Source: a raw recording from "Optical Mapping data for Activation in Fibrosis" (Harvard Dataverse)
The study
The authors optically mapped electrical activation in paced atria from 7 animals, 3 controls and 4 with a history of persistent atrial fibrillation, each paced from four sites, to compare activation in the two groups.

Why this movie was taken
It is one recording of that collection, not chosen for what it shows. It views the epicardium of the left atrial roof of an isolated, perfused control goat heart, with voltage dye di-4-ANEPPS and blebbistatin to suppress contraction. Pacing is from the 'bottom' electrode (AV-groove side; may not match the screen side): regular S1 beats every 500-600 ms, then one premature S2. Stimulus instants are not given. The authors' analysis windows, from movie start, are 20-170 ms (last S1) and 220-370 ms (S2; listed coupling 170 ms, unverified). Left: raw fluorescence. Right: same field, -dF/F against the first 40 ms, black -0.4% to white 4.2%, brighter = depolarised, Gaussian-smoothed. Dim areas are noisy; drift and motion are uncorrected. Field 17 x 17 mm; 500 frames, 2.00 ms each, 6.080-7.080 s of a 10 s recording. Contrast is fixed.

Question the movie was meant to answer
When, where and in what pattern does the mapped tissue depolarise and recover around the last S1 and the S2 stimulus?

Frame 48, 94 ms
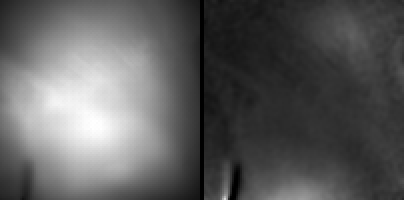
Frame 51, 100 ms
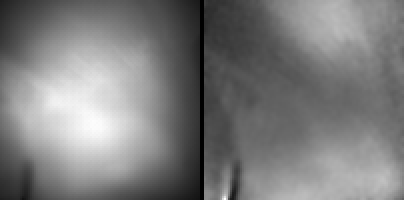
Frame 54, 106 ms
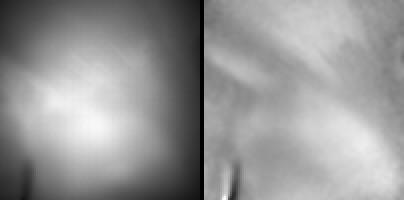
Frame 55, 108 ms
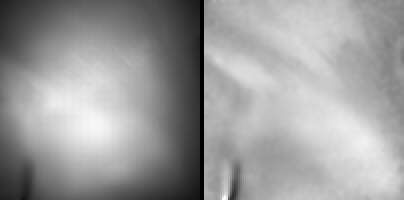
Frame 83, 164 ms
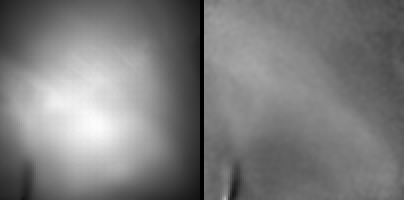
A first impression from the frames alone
Tissue ahead of the front rises diffusely in paced beats, but much less ahead of the unscheduled front. Seen: at 100 and 272 ms, when only the lower and upper regions are strongly depolarised, the sheet between them is already clearly and fairly evenly raised several millimetres from either front. At 478 ms the unscheduled wave has a sharp lower border and the lower middle, a few millimetres ahead, is still close to baseline. Established: optical signals sum light from some depth, so deep activation gives a slow foot before the surface upstroke. Inference: lateral scatter alone should give a similar foot ahead of any bright front, so the difference suggests that deeper myocytes lead the epicardium in paced beats but travel more closely with it in the unscheduled beat. The notes offered deep activation or scatter without this comparison. The paced tissue lies between two bright regions, so it receives more scattered light, and the test must allow for that.

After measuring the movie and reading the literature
Slow early glow before paced atrial beats arrive
In one recording of one goat atrium, the middle of the mapped field brightened slowly before two paced beats but more abruptly in one unscheduled beat; blurred light from fronts closing in on both sides can account for about half to two thirds of the difference, and the cause of the rest is untested.

First, what could not be tested or went against the idea. There is no endocardial recording and no measured light spread, so deep activation is untested. The contrast rests on two paced beats and one unscheduled beat in one heart. It did not repeat in either of the two other movies where it could be looked for, and in G19003 it ran the other way (0 of 2).

The reader saw the sheet between two early areas already raised in paced beats, and dark tissue ahead of the unscheduled wave. That mixes two places and two delays. Pixel by pixel it holds in the centre: the slow first half of the upstroke lasts 8.1 and 8.7 ms in the paced beats and 5.6 ms in the unscheduled one, and the unsmoothed panel agrees. It fails in the lower middle, which the reader actually judged at 478 ms (6.4, 7.1, 7.2 ms), and reverses in the lower right. In all three beats, tissue activated late has the longer foot (r 0.70-0.84).

This is what a signal averaged over a volume should do. Paced beats start at the lower edge and upper right and close on the centre late; the unscheduled wave crosses it midway. One light-spread function that fits the unscheduled beat, with smooth surface activation, predicts 6.7, 7.5 and 5.2 ms against 8.1, 8.8 and 5.4 on that grid: about 56% and 68% of the contrast. So averaging could have produced most of it. The paced residual is still three times the unscheduled one.

Two-layer fits put the hidden layer 8.1, 8.4 and 4.9 ms ahead. Fitted to synthetic one-layer data, the same model gives false leads of 5-7 ms, but nearly equal between beats (differences -0.6 to +0.9 ms). The real difference of 3.2-3.5 ms is therefore not mimicked by one smooth layer with the spreads tried. Yet the smooth two-layer fits predict too short a paced foot (6.0-6.4 ms), and interleaved early and late bundles would look the same. A wider spread also reverses which beat fits better. Early deep muscle stays a possibility, not a finding.

The matching paper uses activation time and velocity, and the passages read do not treat upstroke shape. The nearest opened work, PMC4400155, already shows in rabbit ventricle that pacing site changes the depth and scatter shares of the optical upstroke. What is left as new is an atrial example. Paired endocardial mapping would decide it.

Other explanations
1. Scatter with two-sided geometry alone, 40%. For: over half the contrast; foot follows lateness in all 3 beats; no paced effect in the lower middle. Against: structured paced residual; a check control. The spread function is unmeasured and depth-dependent; the edge limit was measured on locally normalised data, so it is approximate; early tissue outside the frame is only loosely allowed for by the fit's padding.
2. Deep layer leads in paced beats, plus scatter, 30%. For: knee near half amplitude, high fractional level at maximum slope (0.71, 0.72 against 0.55), second early area at upper right, excess two-layer lead. Against: twice the freedom, worse predicted foot, no endocardial map.
3. Early and late bundles interleaved in the surface, with direction-dependent conduction, 20%. For: finger-like late bands at upper left; rough single-layer maps fit (RMS 0.016). Against: their early spots look like fitting artefacts. Not separable from 2.
4. Fixed slow tissue upstroke, 5%. Against: same pixels are faster in the unscheduled beat. 
5. Motion, baseline, display or smoothing, 5%. Against: S1 and S2 agree; the left panel, without the stated smoothing, agrees. The same averaging applies to all beats, so it cannot make a contrast by itself.

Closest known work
Nearest: PMC4400155 (opened, passages). Rabbit ventricle; optical upstroke split into depth-weighted and lateral-scatter parts whose shares change with pacing site (atrial 10.2 and 0.0 ms, epicardial 6.1 and 8.2 ms). Same: upstroke shape depends on activation direction. Differs: chamber, species, near-infrared dye, and it had transmural microelectrodes. Left as new here: only an atrial example, comparing two paced beats with one unscheduled beat in the same pixels.
PMC4164003 (opened, passages): simulated ventricle; waves moving toward the surface prolong the lower upstroke, with a hump at 0.1-0.4 near vessels. Similar shape; simulation.
PMC6798176 (opened, passages): mouse ventricle; shallow foot and high VF* across fibres; rise time depends on conduction velocity. Same metrics; different question.
PMC2440455 and PMC1303491 (Zemlin 2008, Hyatt 2003): tried, not in the open collection.
PMC7047215, PMC11584087: abstracts only; atrial endo-epicardial dissociation models, no optical upstroke.

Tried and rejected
- Rough single-layer maps: fit all three beats with 1.2 mm Gaussian blur (RMS 0.016) by creating isolated early spots; not accepted as proof that scatter suffices, but they keep that rival open.
- Gaussian 1.5-2 mm, 1 mm map smoothing: paced foot 7.3-7.7 ms, but spotted maps (shown for 1.5 mm in S1), and finger bands and the 0.38/mm edge argue for a width near 1-1.2 mm (inference).
- Gaussian 1.0 mm, smooth maps: foot only 3.5-3.7 ms.
- Two-layer lead read literally: rejected; single-layer synthetics give 5-7 ms false lead. Only the difference between beats is informative.
- Centre (paced) against lower middle (unscheduled): confounded by tissue and time to arrival.
Not run, because impossible here: endocardial mapping, measured spread function, more unscheduled beats in this heart.

